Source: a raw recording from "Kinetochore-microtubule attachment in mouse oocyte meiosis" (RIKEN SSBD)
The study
The authors ask how the stability of attachments between kinetochores (the sites on chromosomes that bind microtubules) and microtubules is regulated in mouse oocytes during meiosis I, including the roles of Aurora B/C kinases and PP2A phosphatase.

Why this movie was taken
It is one of several recordings of oocytes expressing different PP2A regulatory subunits (B55, B56, PR72), apparently made to compare where they localise. Here the subunit is B55 (by the folder name), fused to three mEGFPs. No drug or other treatment is recorded. Left: confocal fluorescence, a maximum projection of 17 planes 1.5 µm apart; green is the fusion, magenta is H2B-mCherry (chromosomes). Right: transmitted light, middle plane only. Kinetochores and microtubules have no marker of their own. There are 57 frames, about 15 min apart, from 0 to 839.2 min; the stage at the first frame is not recorded. The field is 30 µm (0.068 µm per pixel). Whole-field jumps are probably re-centring. Images are smoothed, gamma 0.8, with fixed contrast per channel, so weak signal may be mostly background; bleaching is uncorrected. Four frames are missing and black.

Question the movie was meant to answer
Where is this PP2A subunit relative to the chromosomes, and does its distribution change over the recording?

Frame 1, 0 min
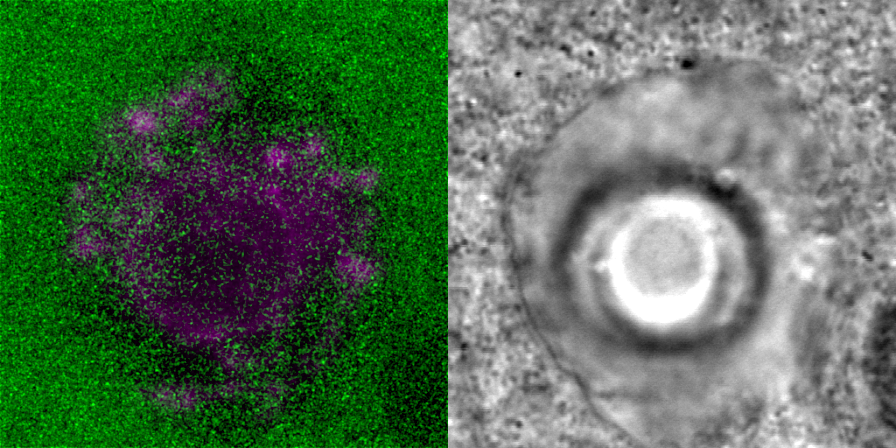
This mouse oocyte is still in prophase I arrest, or has not yet dismantled its nucleus. The large nucleus (germinal vesicle) keeps a smooth envelope against the granular cytoplasm, most clearly along one side, and still holds a prominent round nucleolus. The chromosomes have not condensed into separate bivalents: H2B-mCherry forms scattered patches near the nuclear periphery and a weak haze around the nucleolus.

When arrest ends, Cdk1 activation normally breaks down the envelope and condenses the chromosomes. Microtubules then build a spindle without centrosomes, and kinetochores capture them over several hours before homologues separate and a polar body forms. Aurora B/C phosphorylation destabilises kinetochore attachments, while PP2A can oppose it. PP2A's regulatory subunit largely determines where the phosphatase acts, so the experiment asks whether B55 reaches the chromosomes or stays elsewhere.

For now, B55-3mEGFP is mostly cytoplasmic. Its signal falls sharply across the nuclear region, even in a projection through about 24 µm, and does not concentrate on the H2B patches. The envelope probably keeps this large fusion out, so its absence there says little yet about affinity for chromosomes. The sparse nuclear speckle is probably noise. Envelope breakdown would provide the first real test.

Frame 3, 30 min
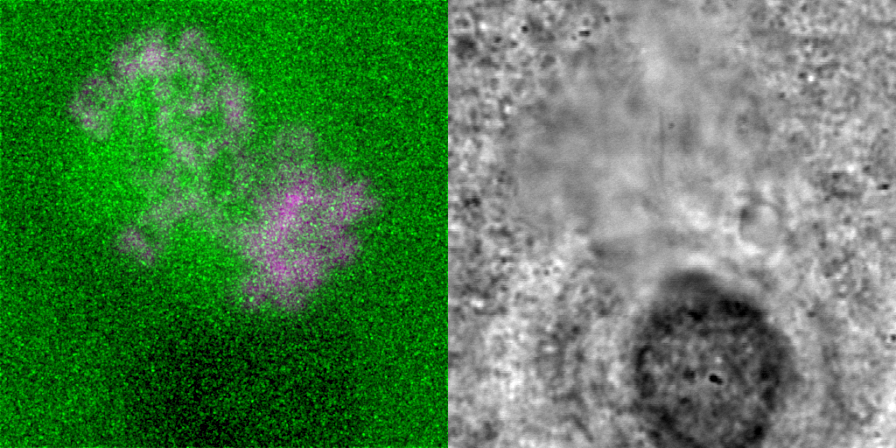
The oocyte has resumed meiosis: its nuclear envelope broke down within one 15 min interval. At 15 min the smooth envelope and nucleolus were still present and B55 was still kept out; by 30 min both have gone and B55 fills the former nucleus. Cdk1 activation, which disassembles lamina, pores and nucleolus together, probably drives this. The scattered H2B patches have become knobbly, thread-like chromosomes, in a loose arc and a denser cluster.

B55 does more than equalise: it is brighter between the chromosomes than in the surrounding cytoplasm. That region is still largely free of granules, so a soluble protein could look enriched simply because organelles take up less of the volume; binding to early spindle material is also possible. B55 forms no distinct foci on the chromosomes and looks weaker over the dense cluster, so nothing yet indicates kinetochore recruitment.

The dark round body that excludes B55 is not the nucleolus, since both were visible at 15 min; it may be an injected oil droplet.

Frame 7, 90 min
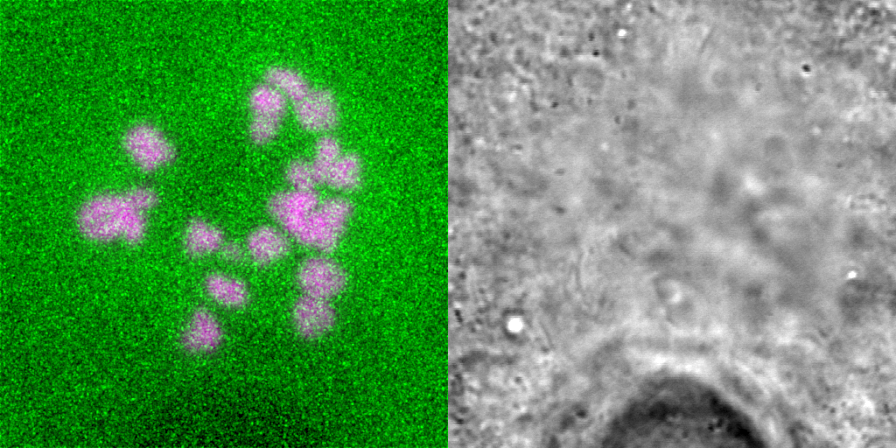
The chromosomes have completed much of their condensation and are spreading apart, as expected in early prometaphase I. The threads of 30 min are compact, smooth-edged bodies by 75 min, many still clumped; 15 min later the clumps have loosened and most bodies stand apart in an irregular ring. They are probably bivalents, with some of the expected 20 overlapping in projection. In other mouse oocytes, newly assembled microtubules form a ball about now and push the chromosomes to its surface, which could explain this open centre, although microtubules are unlabelled here.

B55's strong excess between the chromosomes has shrunk but not vanished. At equal distances from the dark excluding body, which dims signal around it, B55 is still about 5–15% brighter among and just outside the chromosomes than in distant cytoplasm, with a slightly dimmer centre. The bright area roughly matches the granule-poor zone, so a soluble protein filling space that organelles leave free would explain it; in worm oocytes even inert GFP concentrates in this way after envelope breakdown (PMC11222656). A dense microtubule array might cause the dimmer centre. B55 still shows no foci on the chromosomes, though weak kinetochore binding could be hidden in this bright soluble pool.

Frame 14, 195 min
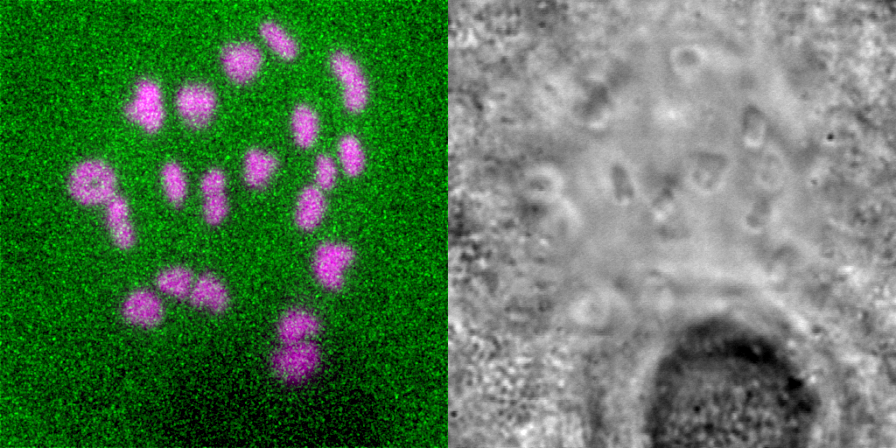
The oocyte is still in prometaphase I. The bivalents have separated into about 20 bodies, the expected number, so homologues remain paired. One has an open ring shape at 195 min, probably held by two chiasmata. They lie around an open centre at 120 min, then spread lengthwise with several inside the outline, but form no equatorial plate. The organelle-poor zone around them has also grown clearer and larger. Expanding microtubules could drive both changes, perhaps as the spindle begins to elongate; kinetochore attachments are probably still unstable and being corrected, though neither is labelled.

B55 gathers at no chromosome or kinetochore, but it remains raised throughout the organelle-poor zone: at equal distances from the excluding body it is about a third brighter there than in distant granular cytoplasm by 195 min. A soluble pool with more free volume among the bivalents is the simplest reading; weak association with spindle material is not ruled out. The chromosome overlying the dark, B55-excluding body keeps strong H2B signal yet has little B55, suggesting that the signal over other chromosomes comes mainly from surrounding cytoplasm. B55 declines overall while H2B stays nearly steady; bleaching, falling expression or optics could contribute.

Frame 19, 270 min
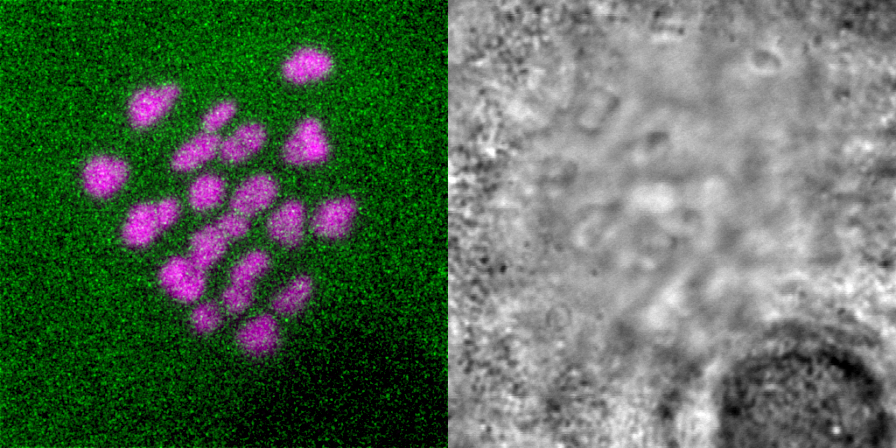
The bivalents are starting to congress, so the oocyte is probably in mid to late prometaphase I. Through 225 min they move only modestly and stay widely spaced; by 255 min they have drawn into a more compact group, with the pair that lay over the dark body now back among the others. Many elongated inner bivalents, earlier mostly parallel to the group's long axis, share a new oblique orientation by 255 min and keep it at 270 min. Faint streaks run the same way in transmitted light, so this may be the spindle axis, with bivalents stretched between opposite poles. Spindle rotation could contribute to the turn. Several bivalents remain outlying, there is no tight plate, and homologues have not visibly separated.

B55 does not respond to this reorganisation. It stays raised across the organelle-poor zone, by about 25–40% over distant cytoplasm at the same distance from the excluding body, while the bivalents themselves are slightly dimmer than their immediate surroundings and carry no foci. If attachments are stabilising, no strong B55 recruitment accompanies it. Its overall fading continues while H2B changes little.

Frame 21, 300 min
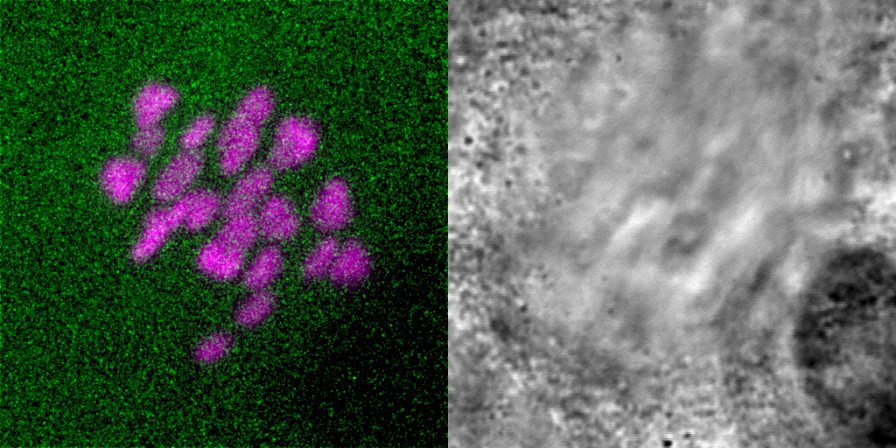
The bivalents are coming under clearer bipolar tension, still in prometaphase I. More of them lie parallel to the oblique axis seen at 270 min, and several are stretched along it, as expected if sister-kinetochore pairs of the two homologues are pulled toward opposite poles while chiasmata hold them together. The streaks in transmitted light sharpen along the same axis by 300 min, supporting it as the spindle axis, although a focus shift in this single plane could contribute.

Congression is uneven. An outlying bivalent at one end of the group has moved inward and elongated by 285 min, and much of the group now forms a broad band across the presumed axis. By 300 min, however, one small body lies well outside the band, probably displaced toward a pole. Its attachments may still be unbalanced or under correction.

B55 stays diffuse, with no focus on stretched bivalent ends or on the outlier. Visible recruitment therefore accompanies neither apparent tension nor misalignment, though weak binding could be hidden.

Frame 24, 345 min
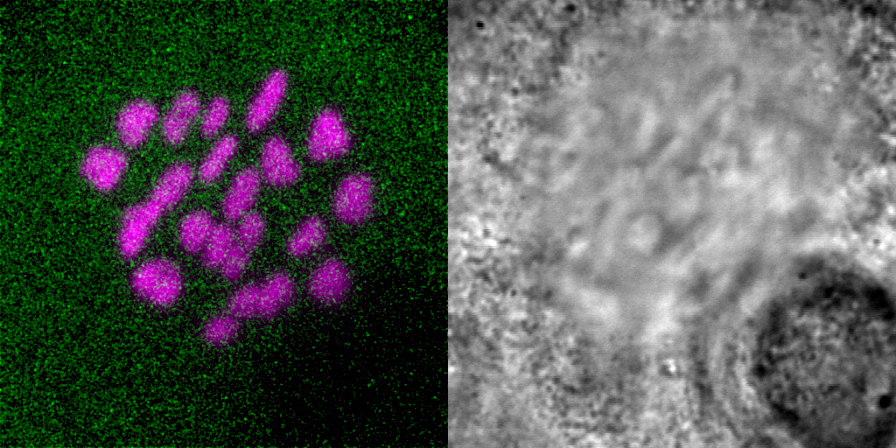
The bivalents have not tightened into a metaphase plate about 5 h after envelope breakdown, and the oocyte still looks like prometaphase I. The broad band seen at 300 min loosened, mainly between 315 and 330 min: bivalents separated, one large rounded bivalent moved from within the group to its edge, and the whole set then held a wide, roughly circular spread. The small outlier is no longer isolated, partly because its neighbours spread out toward it, so it does not show error correction.

Inner bivalents remain stretched along the oblique axis, so some bipolar tension probably persists, while many outer ones look round. Unstable attachments that lose and regain microtubules could explain the loosening. So could the spindle tilting toward the viewer, which would open a plate into a disc in projection; the 300 min band may have owed something to viewing angle too.

B55 stays diffuse. It looks dim on the side of the group nearest the excluding body, which dims signal around it; away from that body it is still somewhat brighter among the bivalents than in distant cytoplasm. No foci appear on stretched or rounded bivalents, but only strong ones would now show, so the rearrangement proceeds without strong recruitment.

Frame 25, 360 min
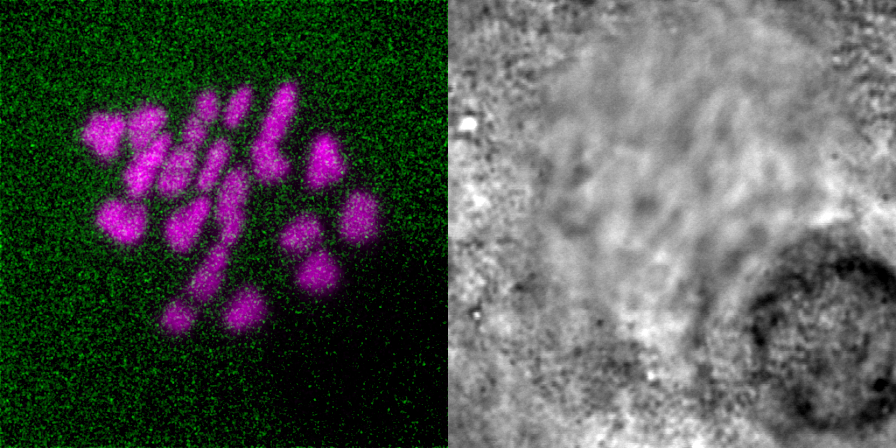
More inner bivalents are now stretched in parallel, so bipolar tension probably persists or is increasing without producing alignment. The overlapping cluster in the middle of the group has opened out, and most inner bivalents now share an axis slightly steeper than at 345 min. The spindle may have turned a little, but its microtubules are unlabelled and the transmitted-light streaks are less distinct.

Several stretched bivalents lie nearly end to end along that axis instead of side by side at an equator, so this is still prometaphase I. Rounder bivalents persist around the edge, especially near the dark body; they may be under less tension or seen end-on. Because so many bivalents show their long sides while the group stays spread, a spindle tilted toward the viewer now seems a weaker explanation for the loose arrangement.

B55 remains diffuse, with no foci at the stretched ends. Its apparent dimness over part of the group follows the excluding body's shadow; at equal distances from that body it is no lower among the bivalents than outside. With this weaker signal, the reorientation can be said to lack only strong recruitment.

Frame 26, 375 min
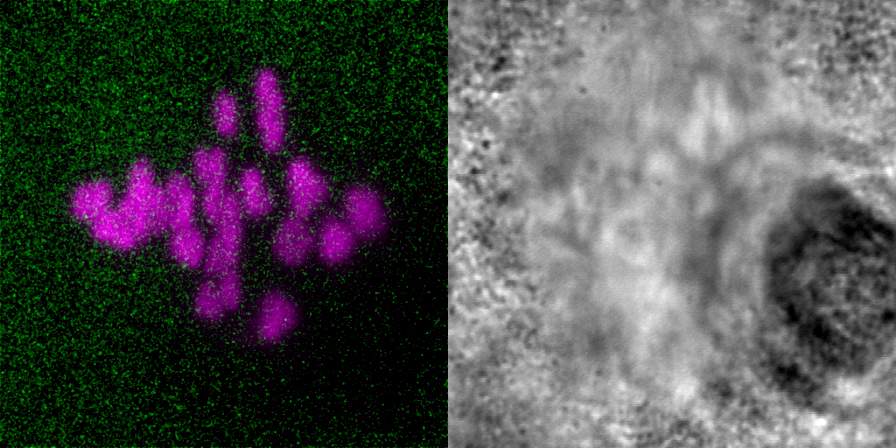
The bivalents are congressing again, but incompletely, so the oocyte is still in prometaphase I. In 15 min many of those that were spread over a wide disc have gathered into a band, with several overlapping at one end, and most elongated ones now lie across it. Their shared axis has turned by roughly 20 to 30 degrees. Because the whole set turns together and shifts relative to the dark body, the spindle itself has probably rotated; some of the narrowing could therefore be a change in viewing angle.

Not all bivalents join the band. Two lie well beyond it toward one presumed pole, one of them strongly stretched, while others form a chain toward the opposite side. The stretched outlier suggests that bipolar pulling can persist away from the equator, so tension and alignment remain uncoupled here.

B55 shows no foci on the banded or outlying bivalents, but its signal has dropped so far that even a focus brighter than the surrounding pool could be missed. It is lowest toward the dark body and not lower among the bivalents at equal distance from it, so regrouping gives no evidence for or against weak recruitment.

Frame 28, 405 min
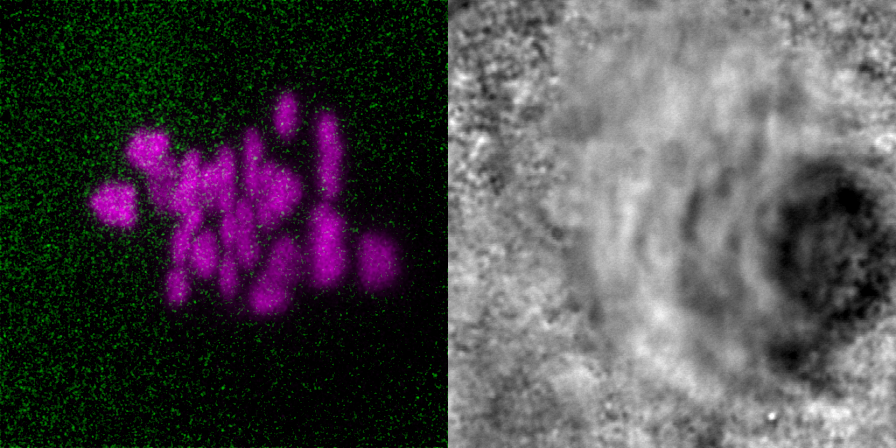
The bivalents are being pulled more strongly along one shared axis, but they have not aligned, so the oocyte remains in prometaphase I. The overlapping cluster at one end of the band resolves by 390 min into separate bivalents, and by 405 min most inner ones are slimmer and nearly parallel. Transmitted-light streaks sharpen along the same direction, strengthening the case that this is the spindle axis; they probably reflect microtubule bundles. Between 390 and 405 min the band and its long axes turn slightly together, suggesting another small spindle rotation.

The set is somewhat shorter along the axis, yet the small poleward bivalent stays outlying, and the stretched one beside it now lies end to end with a neighbour. Two large, rounded bivalents at the opposite edge may be under less tension or seen end-on.

No B55 foci stand out, even on the most stretched bivalents, but the signal is now so near its floor that kinetochore foci could be present and missed. The dim area follows the excluding body's shadow rather than the spindle, so it does not show that B55 is kept out of the spindle. H2B fades far less than B55.

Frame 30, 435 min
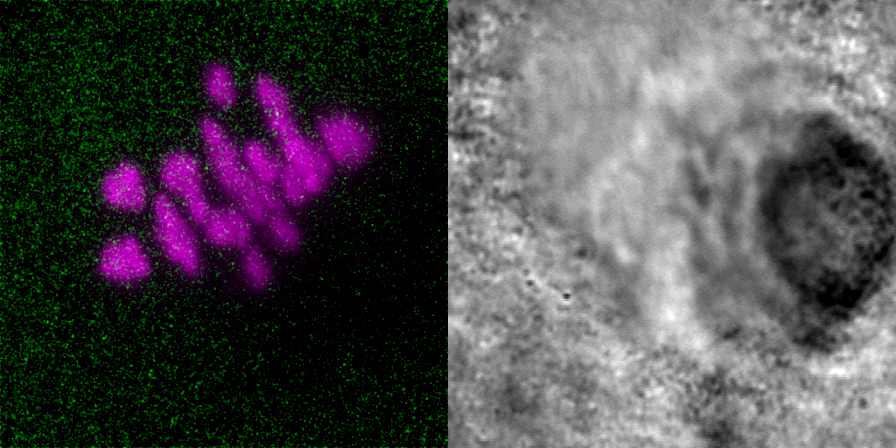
The spindle has probably rotated again, by about 25 to 30 degrees over 30 min, while the bivalents gather into a better-defined band across it. Their long axes, the band and the bivalent near the dark body all turn in the same direction, and the transmitted-light streaks become more oblique too, so rotation of the whole spindle explains this better than separate chromosome movements.

Congression advances mainly by 420 min: bivalents trailing on the side opposite the small outlier move inward and the band narrows. By 435 min some bivalents separate along the band but stay parallel and stretched. Overlap hides several, so the lower apparent number is not evidence of loss. The small bivalent is still poleward and two rounded ones remain at the edge; nearly 7 h after envelope breakdown, this is late prometaphase I, with no anaphase.

B55 remains very weak, and its scattered specks are no commoner on the bivalents than elsewhere and do not mark their ends. At this level a kinetochore focus could be missed, so the absence of visible recruitment during alignment is only weak evidence.

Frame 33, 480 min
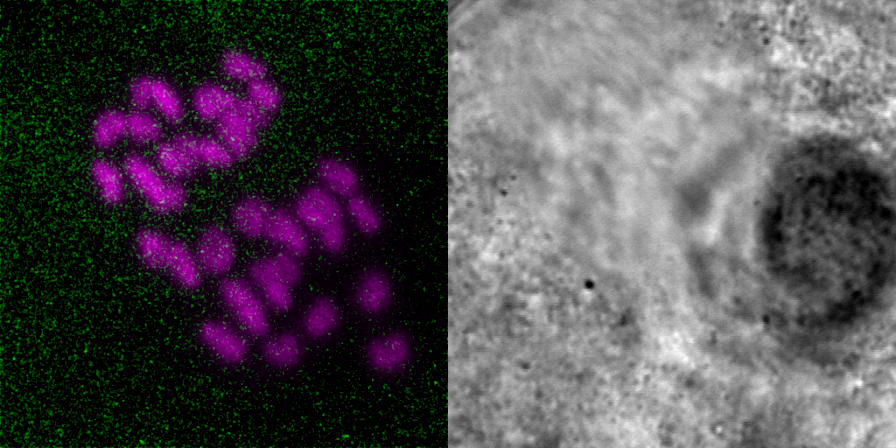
The oocyte has entered anaphase I: between 465 and 480 min the homologues separated, about 7.5 h after envelope breakdown. At 450 min the small outlier has joined the band, and at 465 min the bivalents overlap in one compact group with no poleward outlier, although rounded bivalents remain at the edges; metaphase may therefore have been brief. By 480 min two sets of smaller bodies lie about 11 µm apart along the former stretch axis, confirming it as the spindle axis. No large rounded bivalent remains, so these probably divided too.

Such abrupt, collective separation fits APC/C activating separase, which cleaves arm cohesin and releases the chiasmata. No obvious bridge crosses the gap, but both sets are ragged, and overlap prevents a reliable count to judge segregation. No polar body is visible yet.

B55 shows no enrichment on the separating chromosomes or between them, but its signal is near its floor, so only strong recruitment can be ruled out. Its activity could still change, since the fusion reports location only.

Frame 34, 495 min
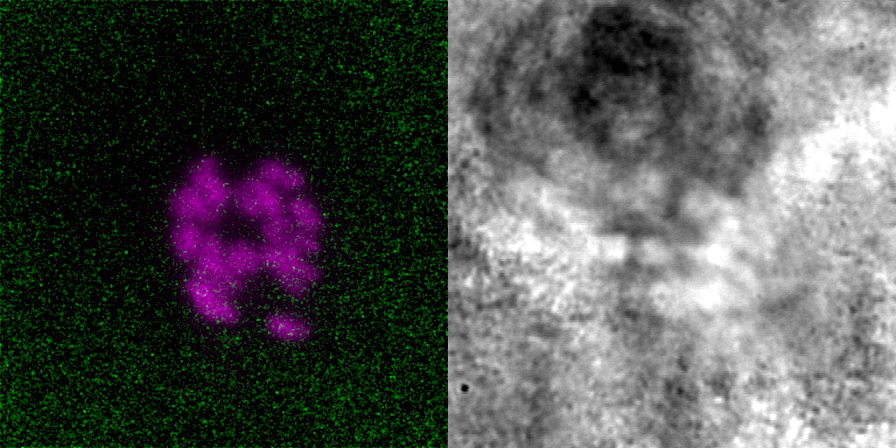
The chromosomes have clustered tightly after anaphase onset, and probably only one of the two sets is in view. The sets separated at 480 min are no longer recognisable as such. Instead, one group about 10–12 µm across, with blurred, merged outlines, surrounds a small open centre, and one body lies apart at its edge. Chromosomes commonly bunch together in late anaphase or telophase I, which would fit.

The group covers about half the area the two sets covered and carries about half their H2B signal, as expected for one set seen nearly end-on with its partner outside the imaged volume, perhaps near a forming polar body. A spindle turned toward the viewer, with both sets overlapping, could look similar in projection. The dark body's large shift may combine re-centring with real movement. No polar body or cleavage furrow is visible, so cytokinesis is unconfirmed, and the separate body cannot be called a lagging chromosome.

B55 is low around the cluster, but this dim area extends up to the excluding body beside it and is probably its shadow. No recruitment to the cluster is visible, although the weak signal could hide it.

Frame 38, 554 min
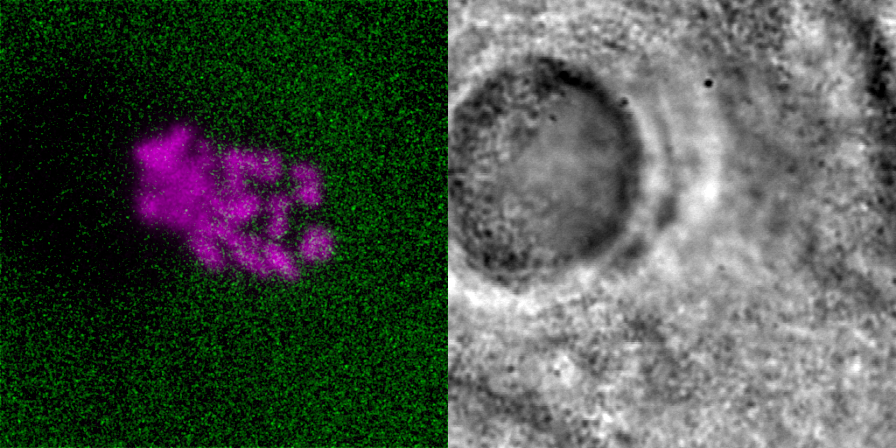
One set of chromosomes stays condensed after anaphase I and begins to loosen, while its partner is not in view. At 510 min the cluster tightens to about 10 µm across and remains packed to 524 min, as expected in telophase I; it has about the area of one separated set, and its H2B signal stays near half of what both sets gave. By 539 min its outline becomes uneven, and by 554 min distinct small bodies are visible on one side. The part nearest the dark body still looks like a dense, blurred mass, but it lies over that body, which blurs and dims what is beside or behind it, so it is probably the rest of the same set and not separate polar-body chromatin.

The chromosomes do not disperse into a nucleus. That fits the normal passage from meiosis I to II, in which a new spindle assembles without DNA replication or lasting decondensation. No polar-body boundary or furrow is clear, so extrusion remains unproven.

B55 concentrates nowhere on the set. Specks over the loose chromosomes are comparable with the surrounding cytoplasm, and the dark body still excludes B55. B55 signal partly recovers, as H2B signal did after 495 min, so the earlier dimming was not only bleaching.

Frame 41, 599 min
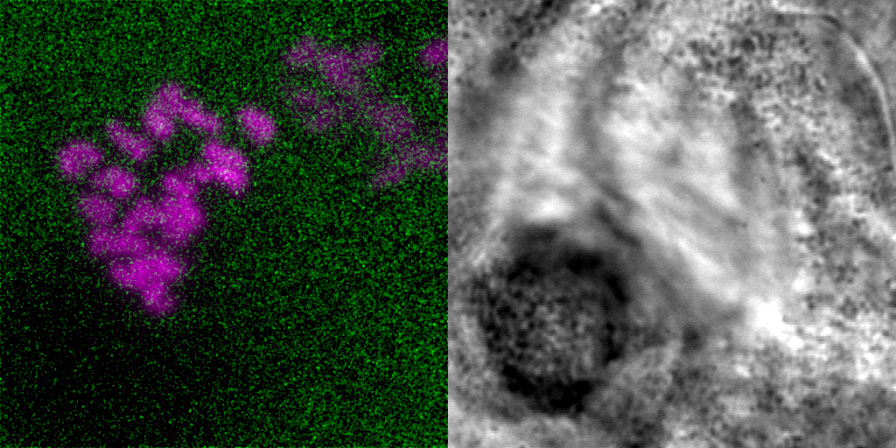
The oocyte has probably gone straight into meiosis II: its chromosomes are separate, condensed bodies, and no nucleus has re-formed around them. The dense mass beside the dark body opens by 569 min into individual chromosomes continuous with the looser ones, so both lobes are one set. The partner enters view at 569 min and is clear by 584 min as a dimmer, blurred group, about 15 µm away, supporting the 495 min idea that it lay outside the imaged volume.

By 584–599 min this second set overlies a granular region with a curved boundary in transmitted light, probably the first polar body, although its membrane cannot be traced all round. Its weak H2B signal may reflect depth. The brighter set keeps rearranging without forming a plate, as expected while a second spindle assembles; overlap prevents counting.

B55 stays diffuse, with no enrichment on either set. It is no weaker around the dim set than in the rest of the field; the lower signal around the bright set lies in the excluding body's shadow.

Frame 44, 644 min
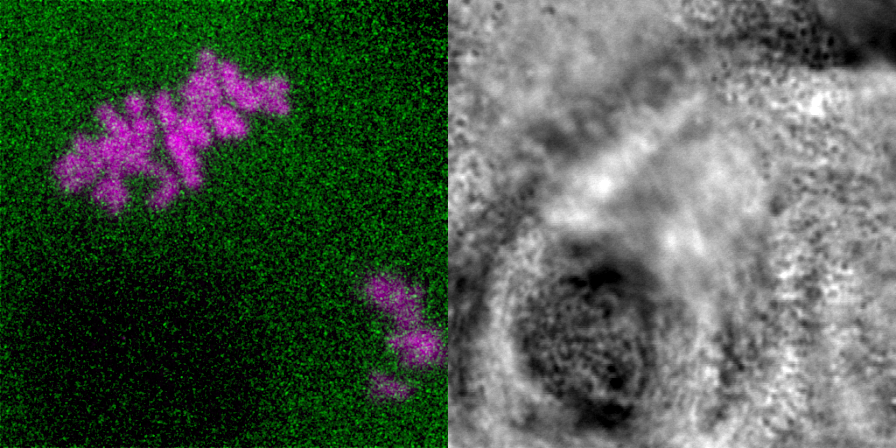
The oocyte's chromosomes are gathering into a band, probably as the meiosis II spindle captures and begins to align them. The loose cluster at 599 min is already narrower by 614 min. By 644 min it is a ragged band about 16 µm long, with many rod-like chromosomes lying across it, some nearly parallel. This would fit sister kinetochores starting to attach to opposite poles, but the band is too uneven to call metaphase II, and a turn toward edge-on view could narrow it too.

The second set swings around the band by about 60 degrees between 614 and 644 min, ending about 20 µm away, while the band itself turns by only about 10 degrees. The two sets therefore do not simply turn together in the plane of view; the second may be moving separately, as a polar body could, or the oocyte may be rolling. No membrane is clear around the second set, now partly out of view, so my 599 min polar-body identification is not strengthened.

B55 stays soluble. It is brighter beyond the band than toward the excluding dark body, but this broad gradient does not follow the chromosomes, and no foci mark them as they align.

